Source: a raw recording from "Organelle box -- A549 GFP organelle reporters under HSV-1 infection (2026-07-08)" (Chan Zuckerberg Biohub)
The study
Live A549 human lung adenocarcinoma cells, each well carrying one GFP-tagged organelle marker, are filmed uninfected or with mCherry-tagged herpes simplex virus 1 (HSV-1) at MOI 3. The collection allows organelles to be compared across conditions. For this marker there are 32 infected fields (wells B1, C1) and 18 uninfected fields (A1, D1); fields of one well may overlap and are not independent replicates.

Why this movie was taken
It is one infected-well field, not chosen for what it shows, so it may be uneventful. Top left: GFP-SEC61B, endoplasmic reticulum (maximum projection, perhaps not the cells' whole depth). Top right: label-free phase, one plane. Bottom left: the virus's mCherry, a signal that fills infected cells, one plane. Bottom right: Hoechst (DNA), one plane. Spinning-disk confocal, 0.351 µm per pixel. Seven frames, at 0, 3, 6, 9, 12, 15 and 18 h after virus was added; cells can move, divide or detach unseen between frames. Contrast is fixed; fluorescence is reduced in size and shown with gamma 0.7, and the brightest parts can saturate. Bleaching, drift and focus are uncorrected.

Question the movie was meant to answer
Do the ER marker, cell shape, DNA stain and viral mCherry signal change over 18 h after virus addition, and if so when and in which cells?

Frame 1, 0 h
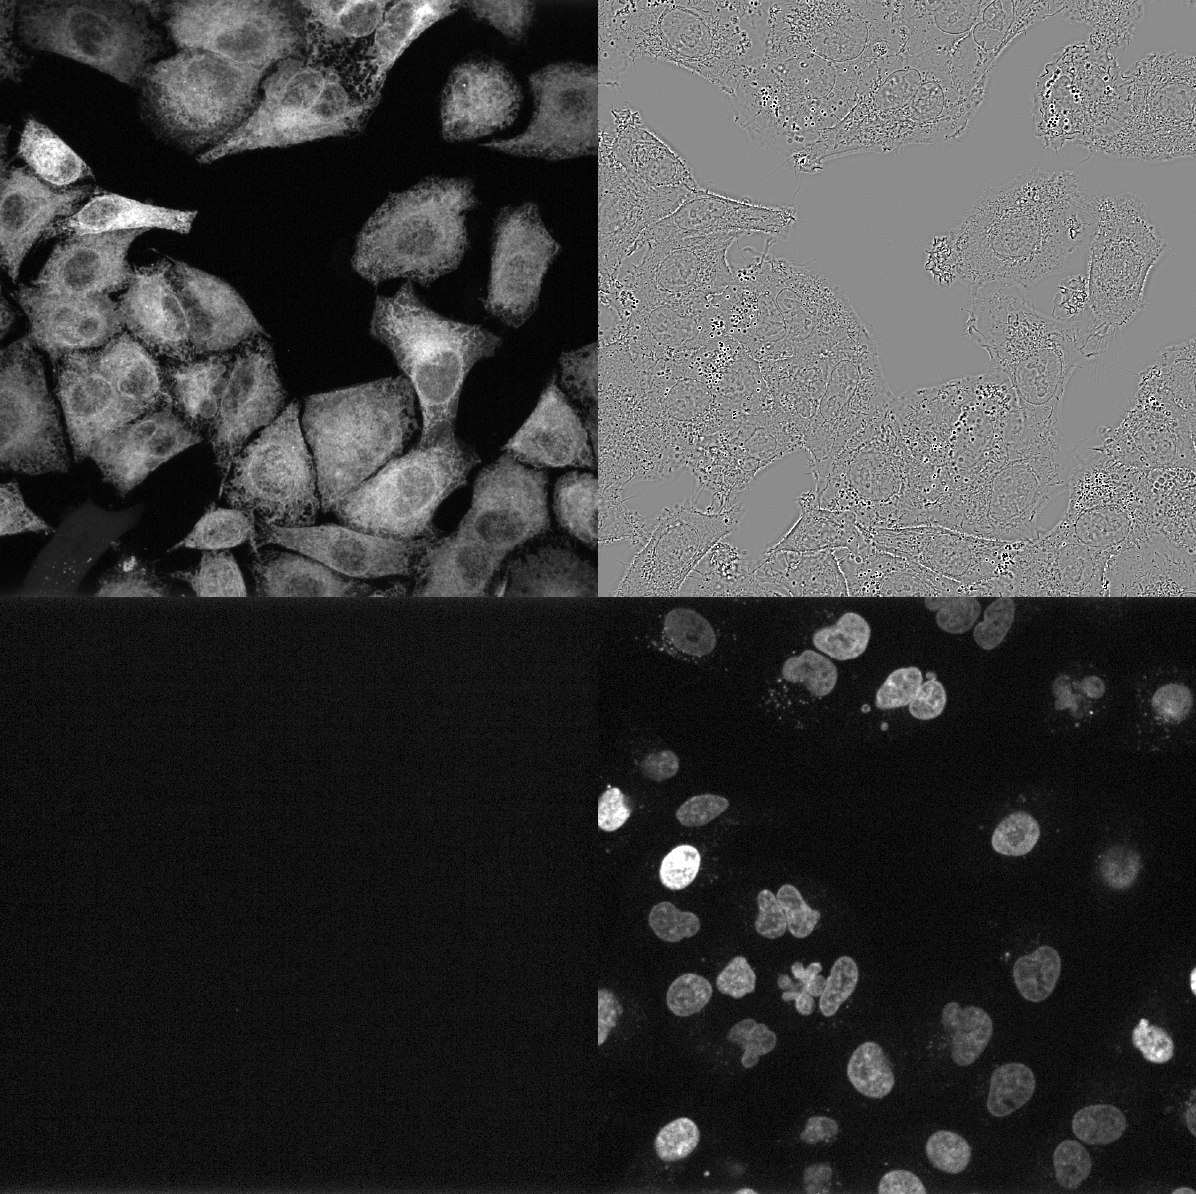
These A549 cells, an alveolar epithelial cancer line, carry GFP on SEC61B, a subunit of the translocon through which ribosomes thread new secretory and membrane proteins into the ER. The ER is continuous with the nuclear envelope, so the marker outlines nuclei, packs densely around them and opens into a lacy tubular network at thin cell margins. SEC61B level varies between cells, and one elongated cell at the lower edge of the group has almost none.

From other work, HSV-1 delivers its genome to the nucleus, replicates there in compartments that push host chromatin outward, makes glycoproteins at the ER and buds capsids through the nuclear envelope. The virus therefore loads both structures marked here, and mCherry should report when each cell begins strong viral expression.

At 0 h no cell shows mCherry above background, as expected before viral genes have had time to be expressed. The cells are flat, spread and mostly in contact, with extended edges bordering open space and refractile granules in some. Most nuclei are oval with textured chromatin, but several are already lobed or fragmented, including a flower-shaped one within the cell group. Those shapes predate any viral effect, so irregular nuclei alone cannot later be taken as evidence of infection.

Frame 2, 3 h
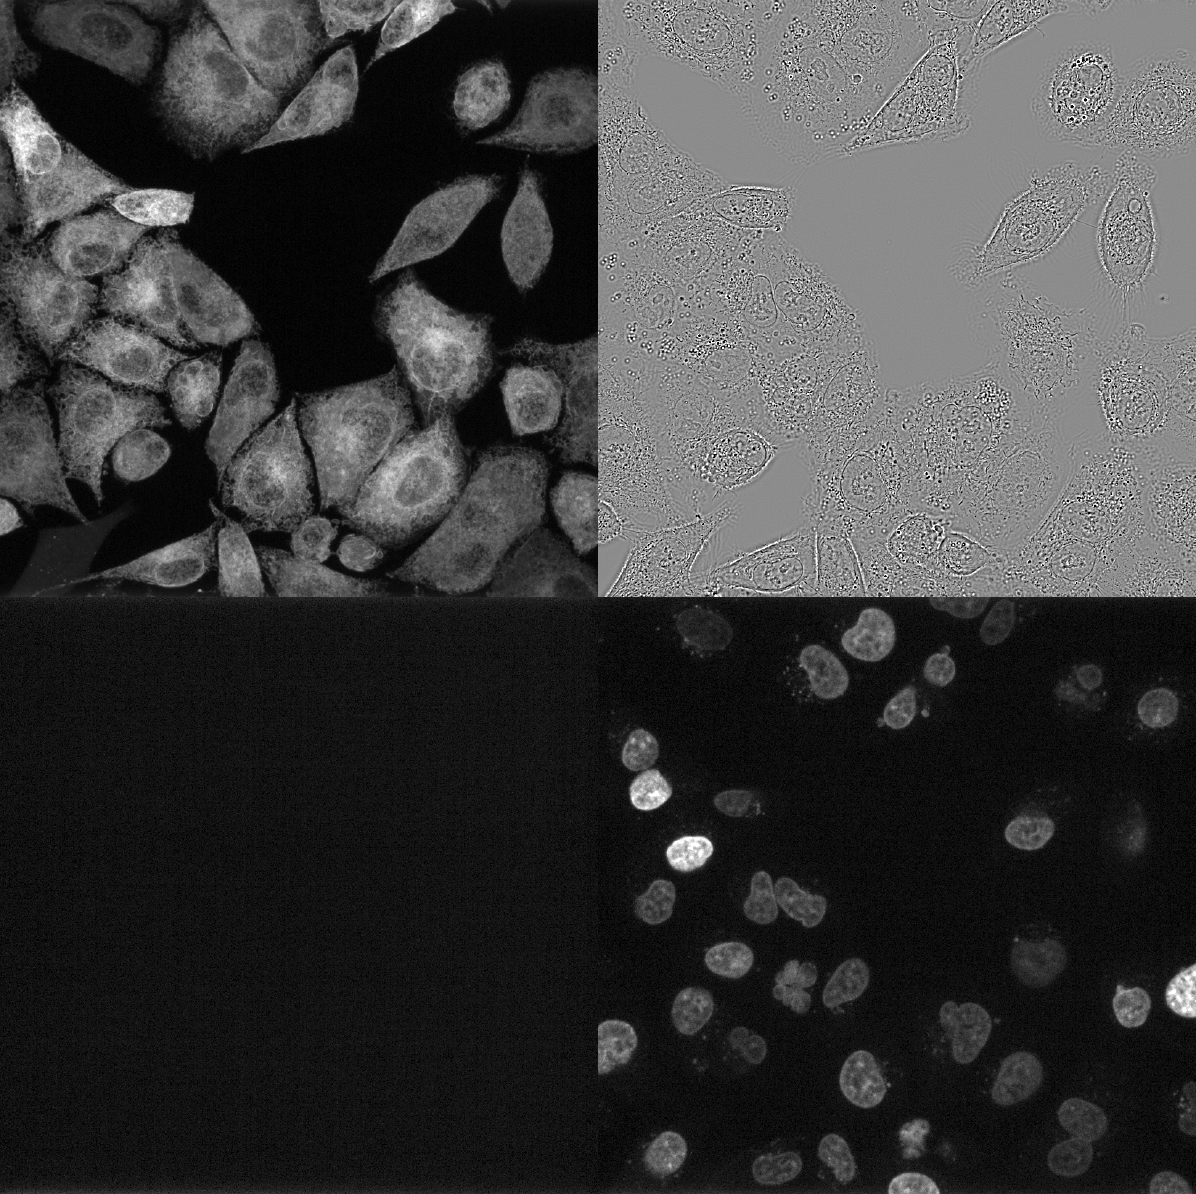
The cells are moving and some are contracting, but none yet shows mCherry above background, so no cell can be called infected from this signal. At 3 h, virus may already have entered and begun immediate-early and early expression without enough reporter to detect.

The two isolated cells in the open space have pulled in their broad margins and become spindles, one trailing retraction fibres in phase. The cell with the fragmented nucleus at upper right has contracted, and a cell with a lobed nucleus at the group's lower edge has rounded up. Their ER looks denser and smoother, probably because the same membrane is packed into a thicker cell body. Neighbours that stay spread keep a reticular ER and clear nuclear outlines. Uninfected fields spread slightly further over the same three hours, so a general handling effect is unlikely; early viral effects are possible, but ordinary motility could still explain single cells.

Two small round cells now lie where one elongated cell was, perhaps daughters of an unseen division. Most nuclei keep textured chromatin, with no consistent DNA change.

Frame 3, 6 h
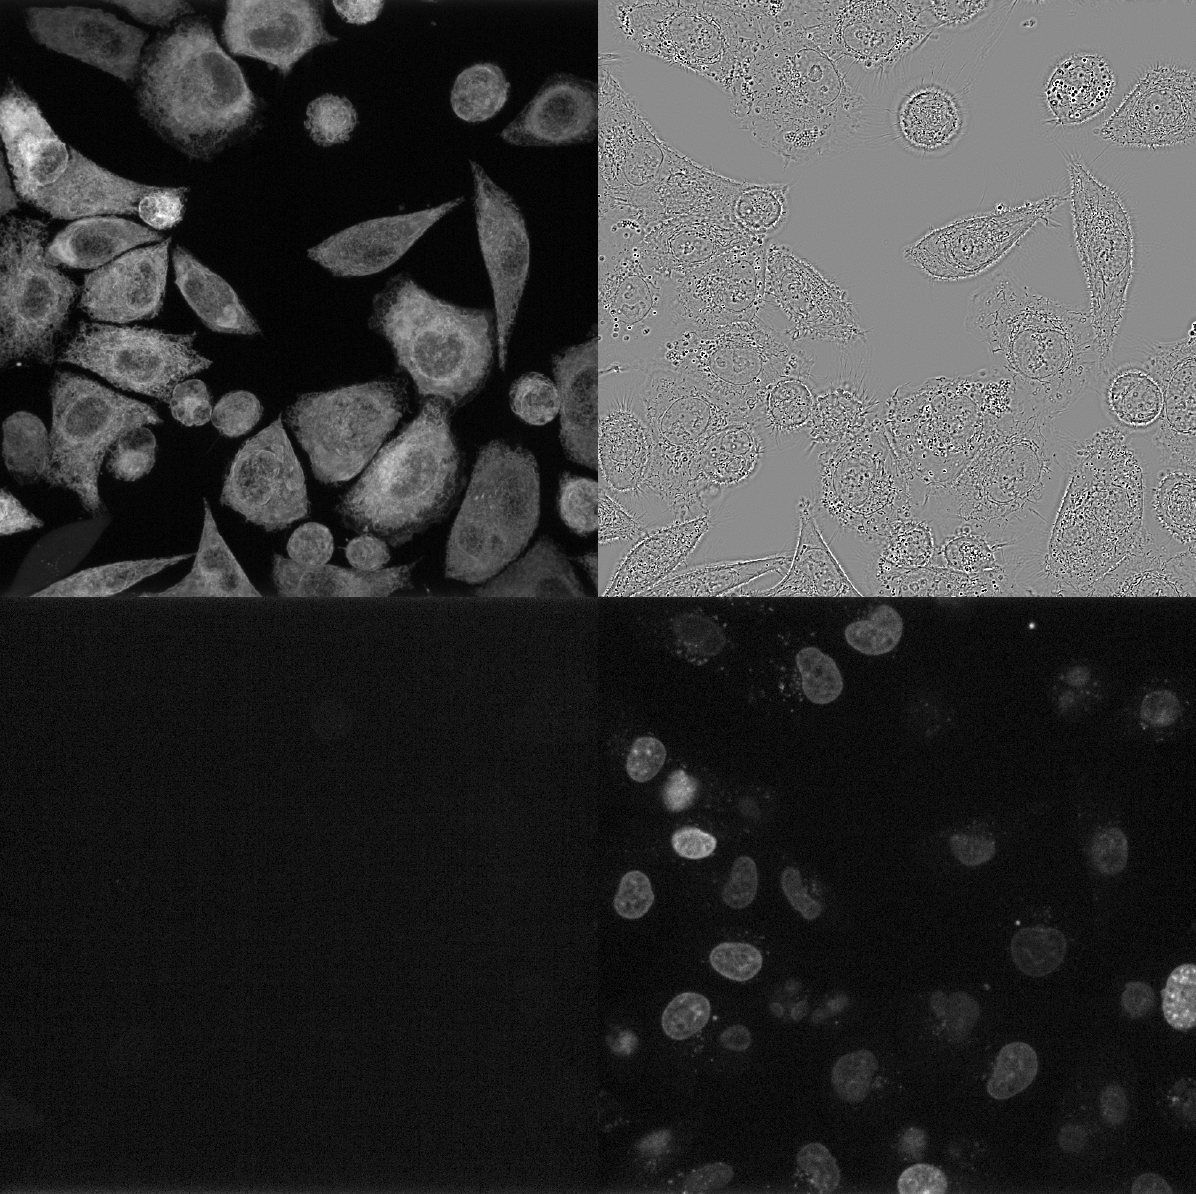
Contraction has spread through the group, and cells are losing contact with their neighbours. A spindle cell at the upper edge has rounded into a sphere with fine retraction fibres, and several cells at the left and centre have balled up. Others have narrowed, opening gaps in the sheet: the area covered by SEC61B-bright cells has fallen from about 64% to 53% of the field since 3 h. Uninfected fields keep filling in over the same hours, so this is probably an early cytopathic effect, since HSV-1 is known to disrupt cytoskeleton and adhesion, rather than handling or light stress.

The first viral expression is just detectable. The rounded upper cell and a wedge-shaped cell at the left edge both carry a very faint uniform mCherry signal, with possible weaker traces in a few others, including the right-hand spindle. Most rounded cells show none, so contraction runs ahead of the reporter.

The ER follows cell shape: it is compact in balled cells and gathered to one side in one of them, while still-spread cells keep a reticular network. Several nuclei of rounded cells look dim or blurred, probably lifted from the single Hoechst plane rather than losing DNA. The two small round cells have not respread, as daughters usually would, which weakens the division idea.

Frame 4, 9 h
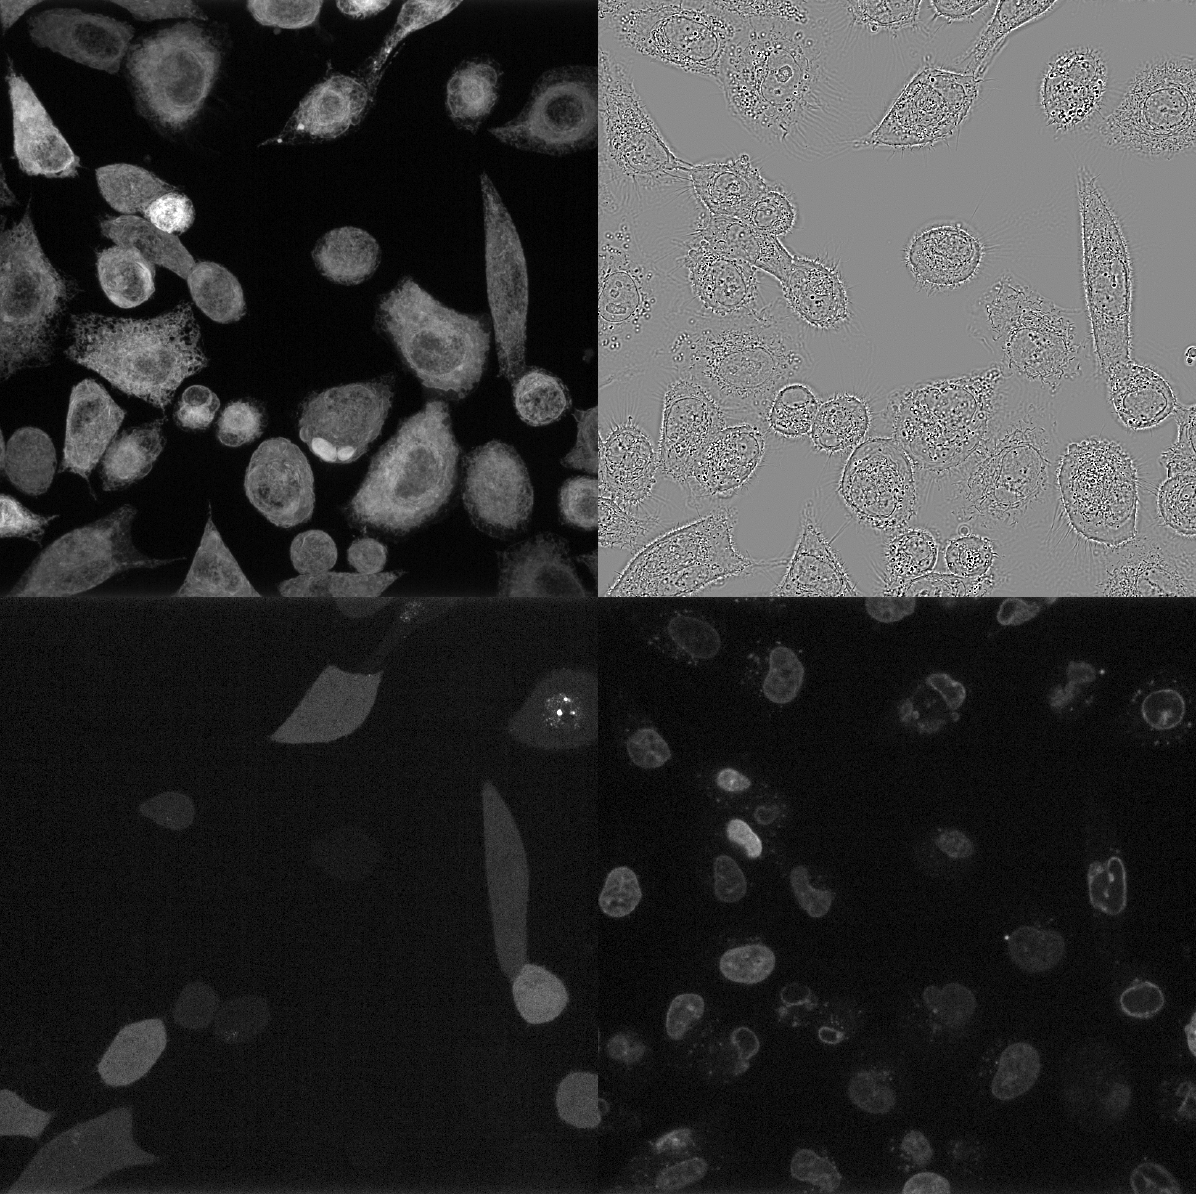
HSV-1 gene expression has now become detectable in a subset of cells, and their nuclei are reorganising. mCherry fills about ten cells, including the right-hand spindle and the round cell touching it, and is fainter in about four others. The positive cell at the upper edge lies where the faint disc was at 6 h, so that disc was probably real early expression. It is now angular rather than round, so rounding can reverse.

Hoechst has shifted to a thin rim around a dim interior in several positive nuclei, including the spindle, its round neighbour and a pair of round cells at the centre, one of which carried the flower-shaped nucleus at 0 h. Uninfected fields show no comparable rims at this time. This fits viral replication compartments, whose growth is known to push host chromatin to the nuclear edge (PMC6832731). Most negative spread cells keep textured chromatin. One positive cell has bright mCherry puncta over its nucleus, of unclear origin.

SEC61B stays reticular in spread cells and compact in contracted ones. Bright ER lumps have formed at the edge of an mCherry-negative cell with a lobed nucleus, so they cannot be assigned to infection. Several rounded cells remain negative, so shape alone still does not identify infection.

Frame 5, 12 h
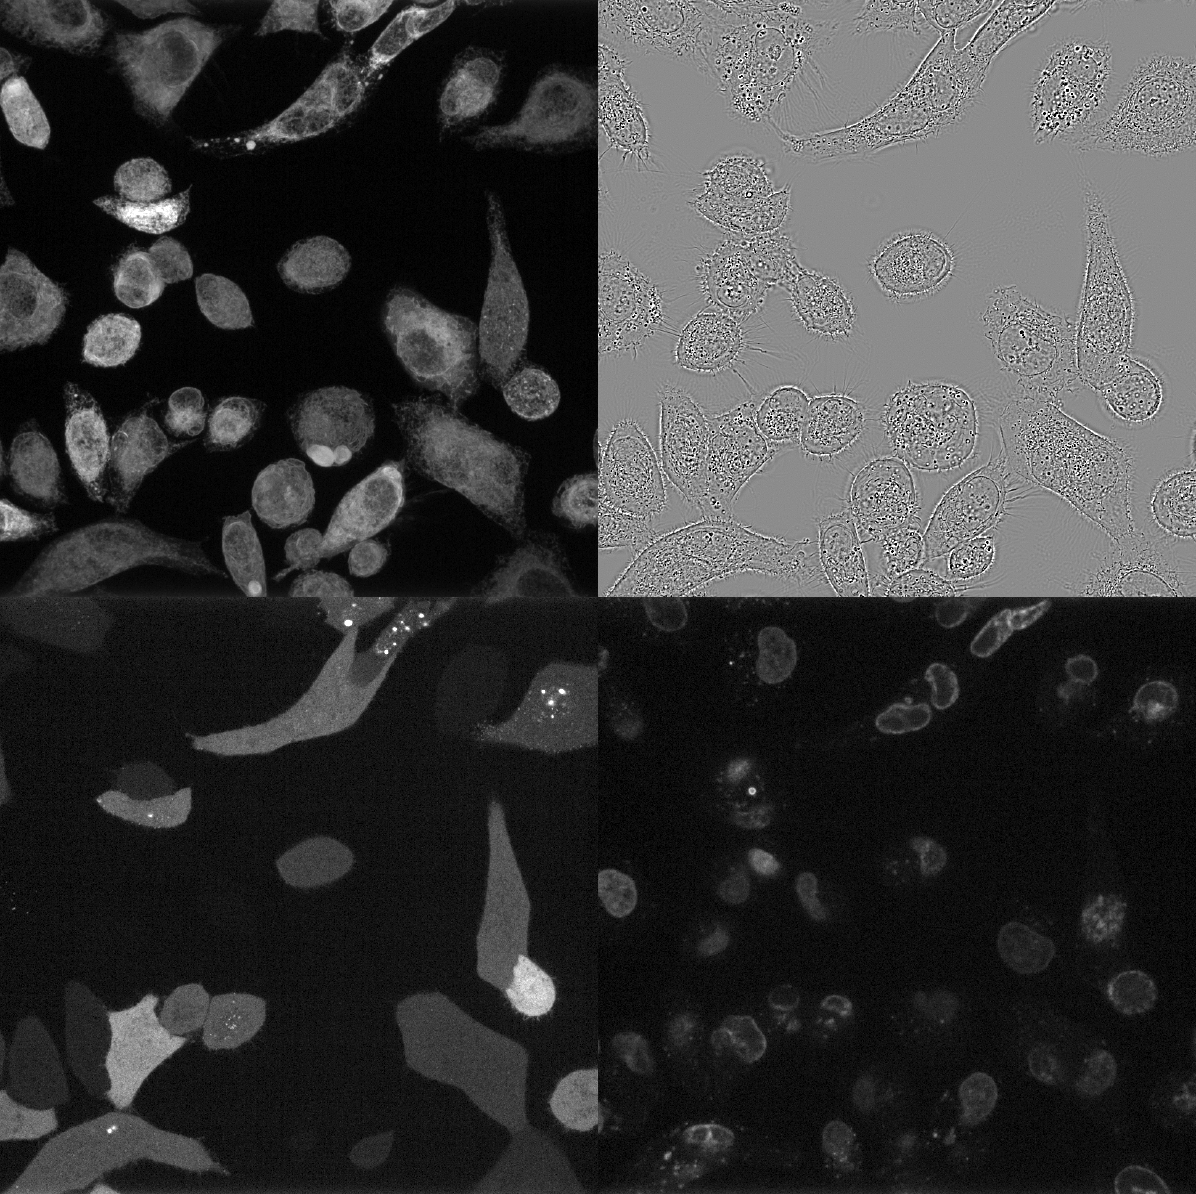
Viral expression has spread to roughly twice as many cells and strengthened in early positives, especially the round cell touching the right-hand spindle and an angular cell at lower left. Differences in viral entry time or genome dose could produce this staggered onset; secondary spread is also possible.

Infection is not simply rounding these cells: the upper-edge positive has stretched into a long process, and the cell with the brightest SEC61B has flattened around its neighbour. Conversely, the cell that was spread and lacy at left centre is probably the new compact cell there, still without mCherry.

SEC61B has become speckled in the spindle and its round neighbour, suggesting local ER reorganisation, while the negative lobed-nucleus cell keeps its bright lumps. The spindle's DNA rim has become clumpy, perhaps through further chromatin displacement or a change of focal plane; its neighbour retains a rim. mCherry puncta now occupy several positives, possibly aggregates or lysosomal protein rather than virions.

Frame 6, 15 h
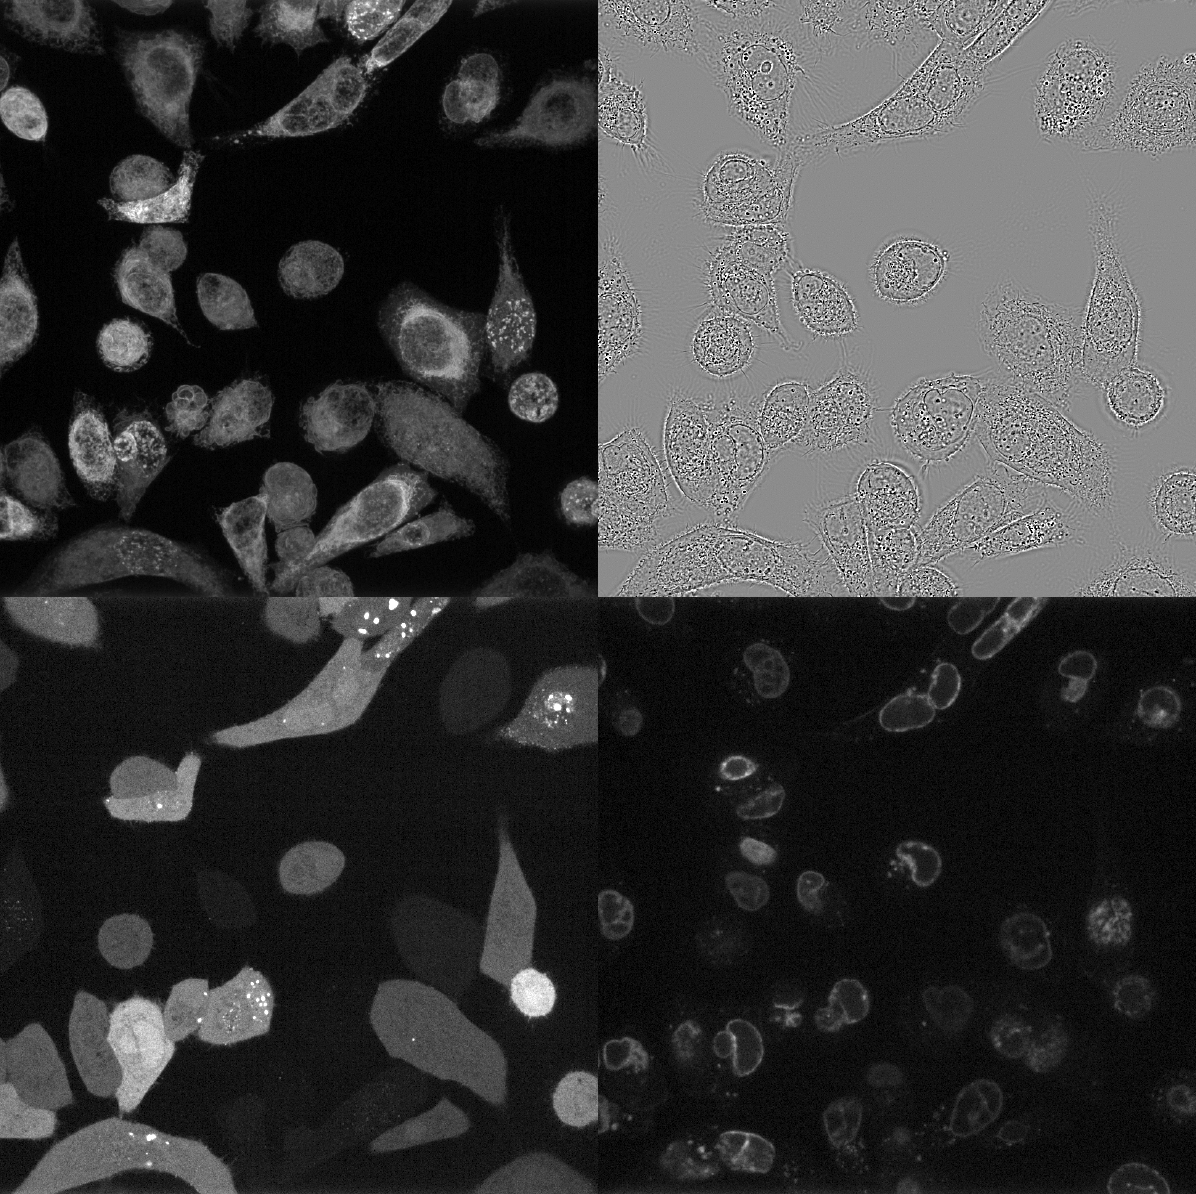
Infection is now remodelling the ER marker itself in some cells. SEC61B has gathered into bright puncta over the nuclei of the right-hand spindle, its round neighbour, the angular strong positive at lower left and the elongated cell at the lower edge, all mCherry-positive. HSV-1 is known to distort nuclear membranes during capsid egress, so these may be envelope folds or ER clusters; a projection cannot separate them. The large polygonal positive and the long upper cell lack such strong puncta, so expression alone does not predict the response.

mCherry has risen in the left-hand cells and appeared in a previously negative sphere. DNA rims are clearer in many nuclei. The broad upper-left cell is developing one while still without mCherry, and because uninfected fields have very few nuclei like this, a rim may mark infection before the reporter is detectable.

The lobed-nucleus cell, still negative, has lost its ER lumps, so they were transient. One of the paired central positives has respread. Its partner's ER outlines several small compartments around separate pieces of DNA; that nucleus was already flower-shaped at 0 h, so this probably reflects its old lobes rather than fragmentation caused by infection.

